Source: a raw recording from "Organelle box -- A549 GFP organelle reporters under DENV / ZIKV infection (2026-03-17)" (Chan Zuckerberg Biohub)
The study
Live A549 human lung adenocarcinoma cells, each well carrying one GFP-tagged organelle marker, were imaged in 3D on a spinning-disk confocal under four conditions: two uninfected replicate wells, a Dengue-virus well and a Zika-virus well. For this marker there are 9 Zika, 9 Dengue and 17 uninfected fields.

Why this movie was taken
It is one field of the Zika-virus well D5, part of a systematic collection for comparing organelle markers across conditions; it was not chosen for what it shows. Left: GFP-tagged G3BP1, a marker for stress granules, as the archive's maximum projection, which may not span the whole cell depth (gamma 0.7; brightest parts can saturate). Right: label-free phase, one plane. There are only 5 frames, at 0, 6, 12, 18 and 24 h after the first; filming began a few hours after virus was added, dose not given. Scale 0.353 µm per pixel. No channel reports which cells are infected. Cells can move, divide or detach unseen between frames. Bleaching, drift and focus are not corrected. Fields of one well may overlap and are not independent replicates.

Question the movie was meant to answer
In a well given Zika virus, does the distribution of G3BP1 or the appearance of the cells change over 24 h, and if so, when and in which cells?

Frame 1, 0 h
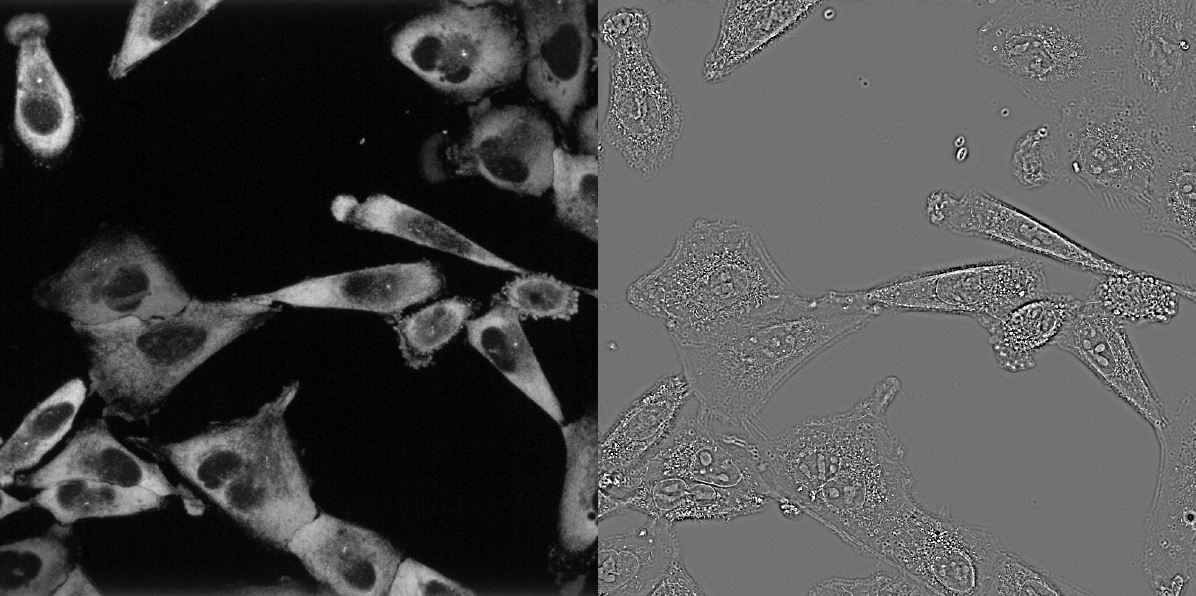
A549 cells keep G3BP1, an RNA-binding protein, mostly dissolved in the cytoplasm while their ribosomes are translating. When stress stalls initiation, for instance when PKR senses viral double-stranded RNA and phosphorylates eIF2α, released mRNA binds G3BP1 and the two condense into stress granules. The same RNA can instead activate RNase L, which in this cell type yields smaller, rounder G3BP1 bodies without needing PKR (PMC7008361). Zika virus replicates on remodelled ER membranes near the nucleus. In other work it often suppresses granule assembly; G3BP1 gathered at its replication sites in liver cells (PMC6613768) but was not enriched there in A549 (PMC10830107). Exposed cells could therefore form granules, redistribute G3BP1 more subtly, or show no change while infected.

At this point, a few hours after virus was added, G3BP1 is in its unstressed state in nearly every cell: it fills the cytoplasm evenly and is largely excluded from the nuclei. Many cells, flat and spindle-shaped alike, hold one or a few small puncta beside the nucleus. Uninfected cells carry the same puncta, so they are probably a normal feature of this line rather than a response to virus.

The culture is sparse, with flat, spread cells, spindle-shaped cells and two compact cells with knobbly edges, perhaps rounding or poorly attached. Compact cells look brighter, probably because they are thicker or express more G3BP1-GFP. Some cells have two nuclei or a lobed one.

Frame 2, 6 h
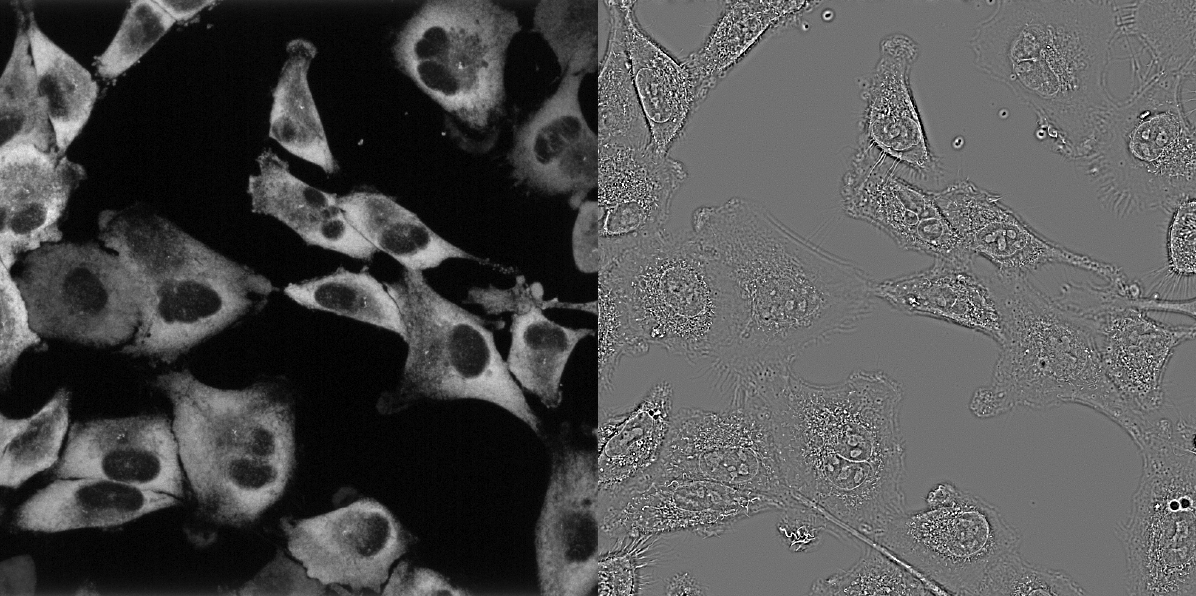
The cells spend these six hours migrating and spreading, with no sign of a coordinated stress response. G3BP1 still fills the cytoplasm and is largely kept out of the nuclei, so most of it remains dissolved. A few small puncta lie near the nuclei of several cells, including the large binucleate one, but they are sparse and faint, much like those at 0 h. No cell shows the many bright cytoplasmic granules expected after a strong block to translation initiation.

Cells have moved in beside the spread pair, which has rearranged but stayed in contact. The two compact, knobbly cells are no longer recognisable, and flatter cells occupy that area. They may have been re-spreading, perhaps after division, rather than failing; moving away or detaching is also possible.

This fits little infection, an early stage before viral RNA has built up, or Zika restraining granule assembly; G3BP1 alone cannot separate these.

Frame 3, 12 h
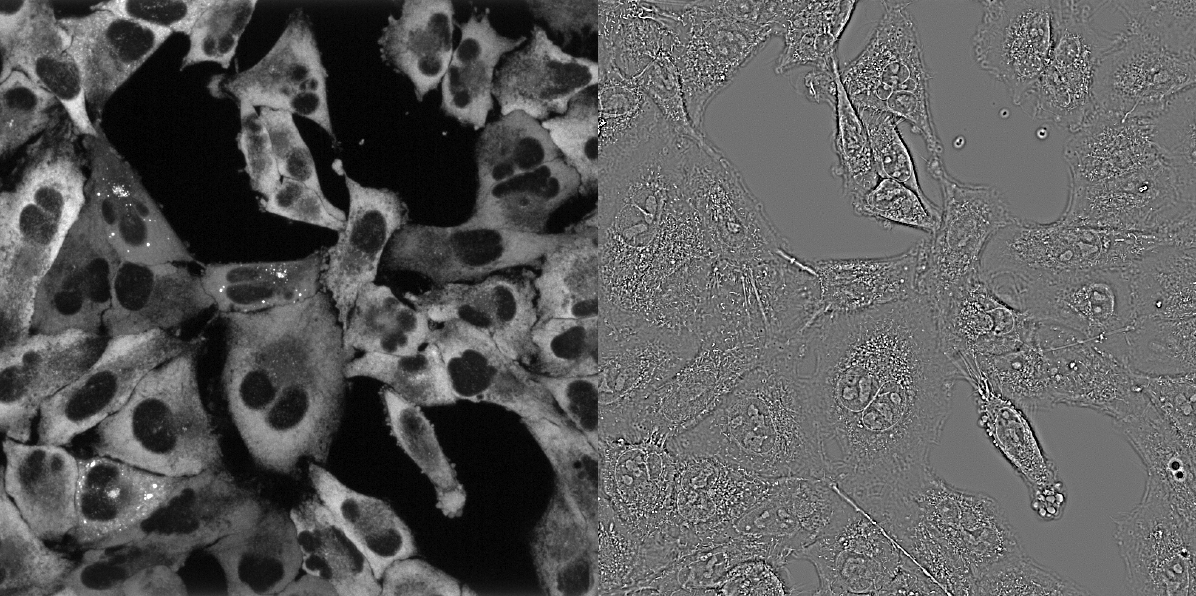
A few cells have now condensed G3BP1 into bright cytoplasmic bodies, the first clear departure from the dissolved state. Three stand out: a triangular cell bordering the gap, the narrow multinucleate cell near its tip, and one in the lower group. In the first two, small puncta crowd beside the nuclei and rounder ones lie scattered. The lower cell differs: an irregular bright mass sits against its nucleus, with coarse clumps and fine grain through a brighter cytoplasm.

These could be stress granules. PKR sensing viral RNA is one plausible trigger, and in other Zika-infected A549 cultures eIF2α phosphorylation rises only after about 12 h of infection (PMC10653888). Small round bodies would also suit RNase L activation, and the irregular mass could be aggregated G3BP1 or another stress. The puncta crowd where unstressed cells already carry a single punctum, so juxtanuclear clustering does not prove a link to viral replication sites.

The remaining G3BP1 in the first two cells is fairly dim, but so are granule-free neighbours, so low expression may explain it better than depletion. These cells stay flat and attached.

Most cells still keep G3BP1 diffuse, including the large binucleate one with only faint specks. The population has filled much of the open space, through migration and probably division, so there is no widespread cell loss. Uneven infection or uneven stress sensitivity could explain this patchiness.

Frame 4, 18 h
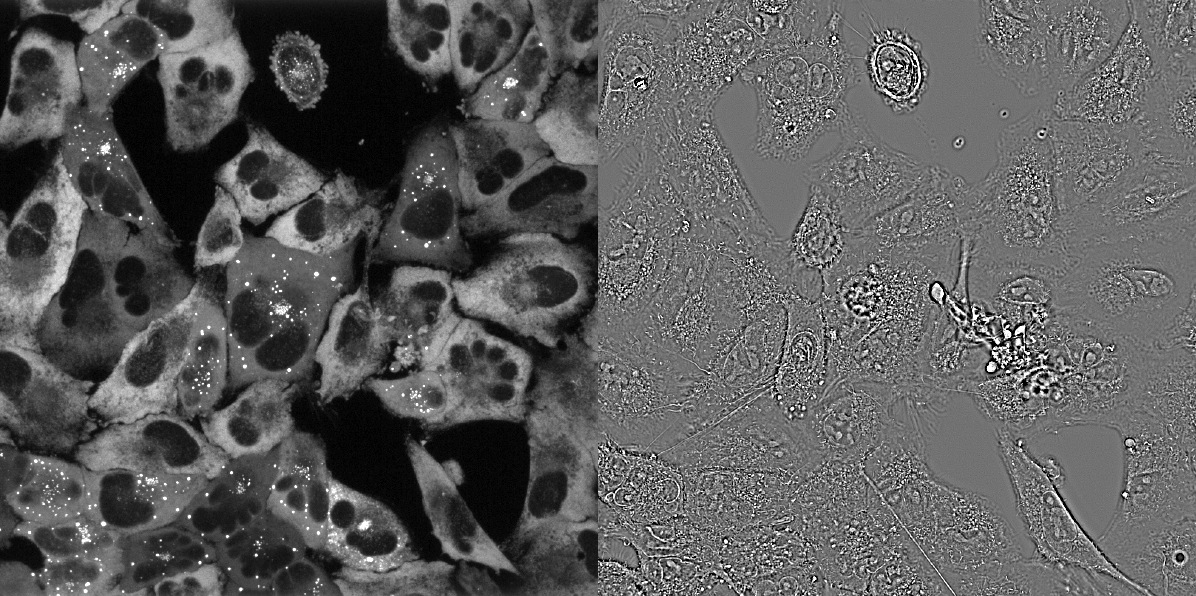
G3BP1 condensation has spread from three clear cells to nearly twenty: most of the lower-left group, several in the centre, and cells near the upper left and upper right edges. The triangular cell has kept its granules and gained more, so they persist or keep re-forming. A large binucleate cell in the centre, probably the one nearly clear at 12 h, now has the same pattern: a tight juxtanuclear cluster plus larger scattered droplets. Its dissolved G3BP1 is only modestly dimmer than before, by roughly a seventh, which fits partial recruitment into granules but also thinning, since its nuclei now look larger and flatter. Some granule-free cells are dimmer still, so a dim cytoplasm alone does not show depletion.

Most of these bodies are small and round, which suits RNase L activation by double-stranded RNA as well as stress granules driven by PKR; G3BP1 alone cannot tell them apart. Asynchronous viral RNA build-up would fit the staggered onset by either route. The neighbouring positive cells could reflect local spread, relatedness or shared stress. If they are infected, Zika is not fully restraining G3BP1 condensation here.

One brighter cell of the lower group shows the other form, an irregular juxtanuclear mass in a grainy cytoplasm.

Most granule-bearing cells remain flat. One isolated, rounded cell with puncta inside now sits in the upper gap, and phase shows blebbed remains over the central group, suggesting local cell death, but its cause and the source cell are unclear.

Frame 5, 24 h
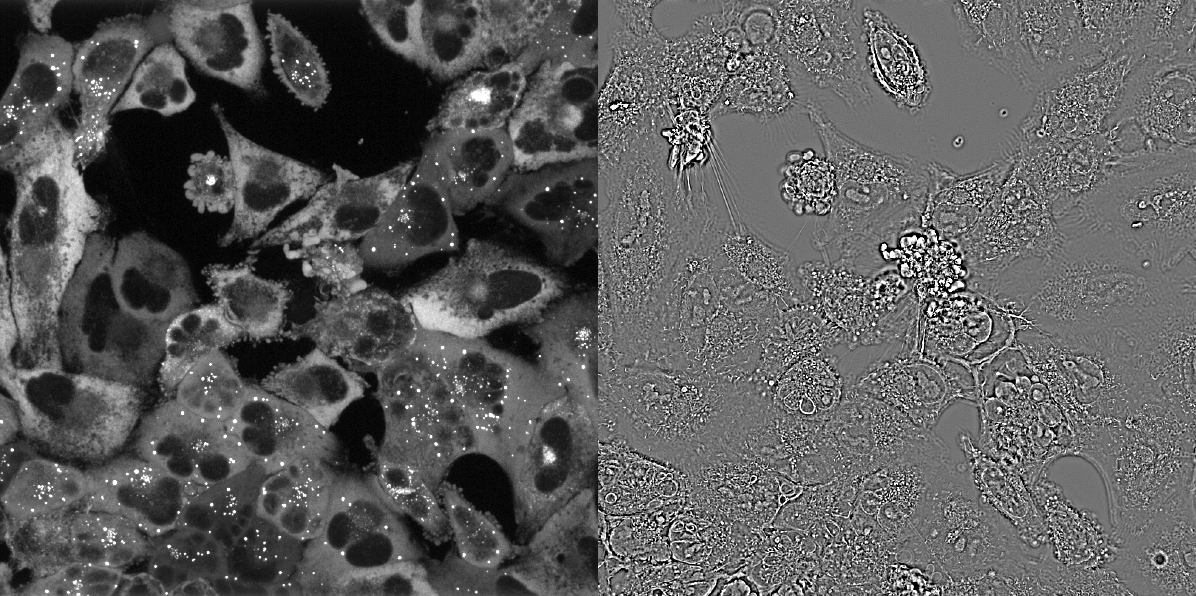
More cells now condense G3BP1, while others retract or break into blebs, so stress and injury both increase. About thirty cells hold granules: most of the lower group, with more now in the centre-right and toward the right and upper right edges, beyond those already positive there. A cell with a many-lobed nucleus, probably the one still diffuse at 18 h, now holds many granules. Its average cytoplasmic signal has fallen no more than that of the field as a whole, so recruitment from the dissolved pool is not shown by dimming. The large-nucleus cell beside the central group keeps its juxtanuclear cluster and scattered droplets.

Two cells that had clear granules at 18 h are lost as flat cells. The triangular cell's area is now an empty gap, and a shrunken, blebbing mass packed with G3BP1 bodies clings to the upper-left neighbour by its edge, with thin retraction fibres reaching across; it is probably that cell or part of it. The large binucleate granule-bearing cell is no longer recognisable, and gaps and shrunken cells occupy its area. Blebbing bodies nearby, two with bright G3BP1 inside, suggest dying cells. Condensation can therefore precede collapse, yet spiky, retracting neighbours lack granules and many granule-bearing cells stay flat, so granules do not simply predict injury. The cell that was rounded at 18 h has elongated again, so its rounding was probably not death.

Two forms persist: round droplets in an even cytoplasm, and dense irregular juxtanuclear masses in a few grainy cells, one of them shrunken. They may be different assemblies or different stages of injury.

Spreading infection with PKR or RNase L activation is plausible, and uninfected wells, which became crowded under the same imaging, stayed almost free of granules. Several cells here remain diffuse, and only infection staining could show which are infected.

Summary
Unstressed A549 cells keep G3BP1 dissolved in the cytoplasm. When translation initiation stalls, released mRNA lets it condense into stress granules; when RNase L is activated by double-stranded RNA, this cell type forms smaller, rounder G3BP1 bodies instead (PMC7008361). At 0 and 6 h nearly all cells kept it diffuse, apart from small juxtanuclear puncta that uninfected cells also have. By 12 h three cells had formed clear bright bodies, while most neighbours had not. Nearly twenty had done so by 18 h and about thirty by 24 h, mostly in the lower group but also in the centre and near the upper edges. Counted automatically, bright bodies went from 19 and 15 to 47, 169 and 252. Many cells combined a tight juxtanuclear cluster with scattered round droplets; a few brighter, grainy cells held an irregular juxtanuclear mass. Dimming of the dissolved pool was slight, so depletion is not established. The population filled much of the open space by 12 h, through migration and probably division. Blebbed remains appeared at 18 h; by 24 h blebbing and retraction had increased, and two conspicuous granule-bearing cells were gone or collapsed. This staggered course fits asynchronous infection with PKR or RNase L activation, but the six-hour gaps make individual cell histories uncertain.

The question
Yes, G3BP1 distribution changes: the 0 and 6 h frames give the diffuse baseline, 12 h shows the first clear granules, and 18 and 24 h show their spread. The earliest responders were the triangular cell, the narrow multinucleate cell and one lower-group cell; the lower group dominated later, with others in the centre and near the upper edges, and several cells stayed diffuse. Cell appearance changed later and locally, with blebbing at 18 and 24 h, and not only in granule-bearing cells. In three fields from the two uninfected wells, bright bodies never exceeded 32 per frame and only one cell, at 18 h, was conspicuously granular, although these cultures also became crowded. Another Zika field and, more weakly, a Dengue field showed the same rise from 12 to 18 h. A virus-linked effect is therefore likely, but it rests on a few fields and one well per virus, and infected cells are unmarked. The proportion of positive cells here is higher than the 10% of Zika-infected A549 cells reported elsewhere at 24 h (PMC10830107), so the type of body needs checking.

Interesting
1. Beside the nuclei of many cells lies a granular, G3BP1-poor zone, probably crowded with organelles; the large binucleate cell has one at 12 h, and uninfected cells have it too. The tight cluster of bodies later forms in such zones, and one right-hand cell has a hazy G3BP1 patch within its zone at 18 and 24 h. The cluster could mark viral replication membranes or simply the centrosome and Golgi region. Confidence is low. Co-staining for double-stranded RNA, NS3 and a centrosome marker, with a diffusible GFP control, would test this.

2. Multilobed or fragmented-looking nuclei are conspicuous, in cells with and without granules. They are also common in the uninfected fields, so this is probably the line's normal state; failed division or fusion could produce them. Their presence is fairly certain; a rise with infection is not. Counting them in DNA- and lamin-stained cells across wells would help.

3. Rounded G3BP1-free spaces crowd some lower-right cells at 24 h. They may be ER-derived vacuoles, as reported in other Zika-infected cells (PMC6971992), or nuclear lobes. Confidence is low; ER and DNA markers would distinguish them.

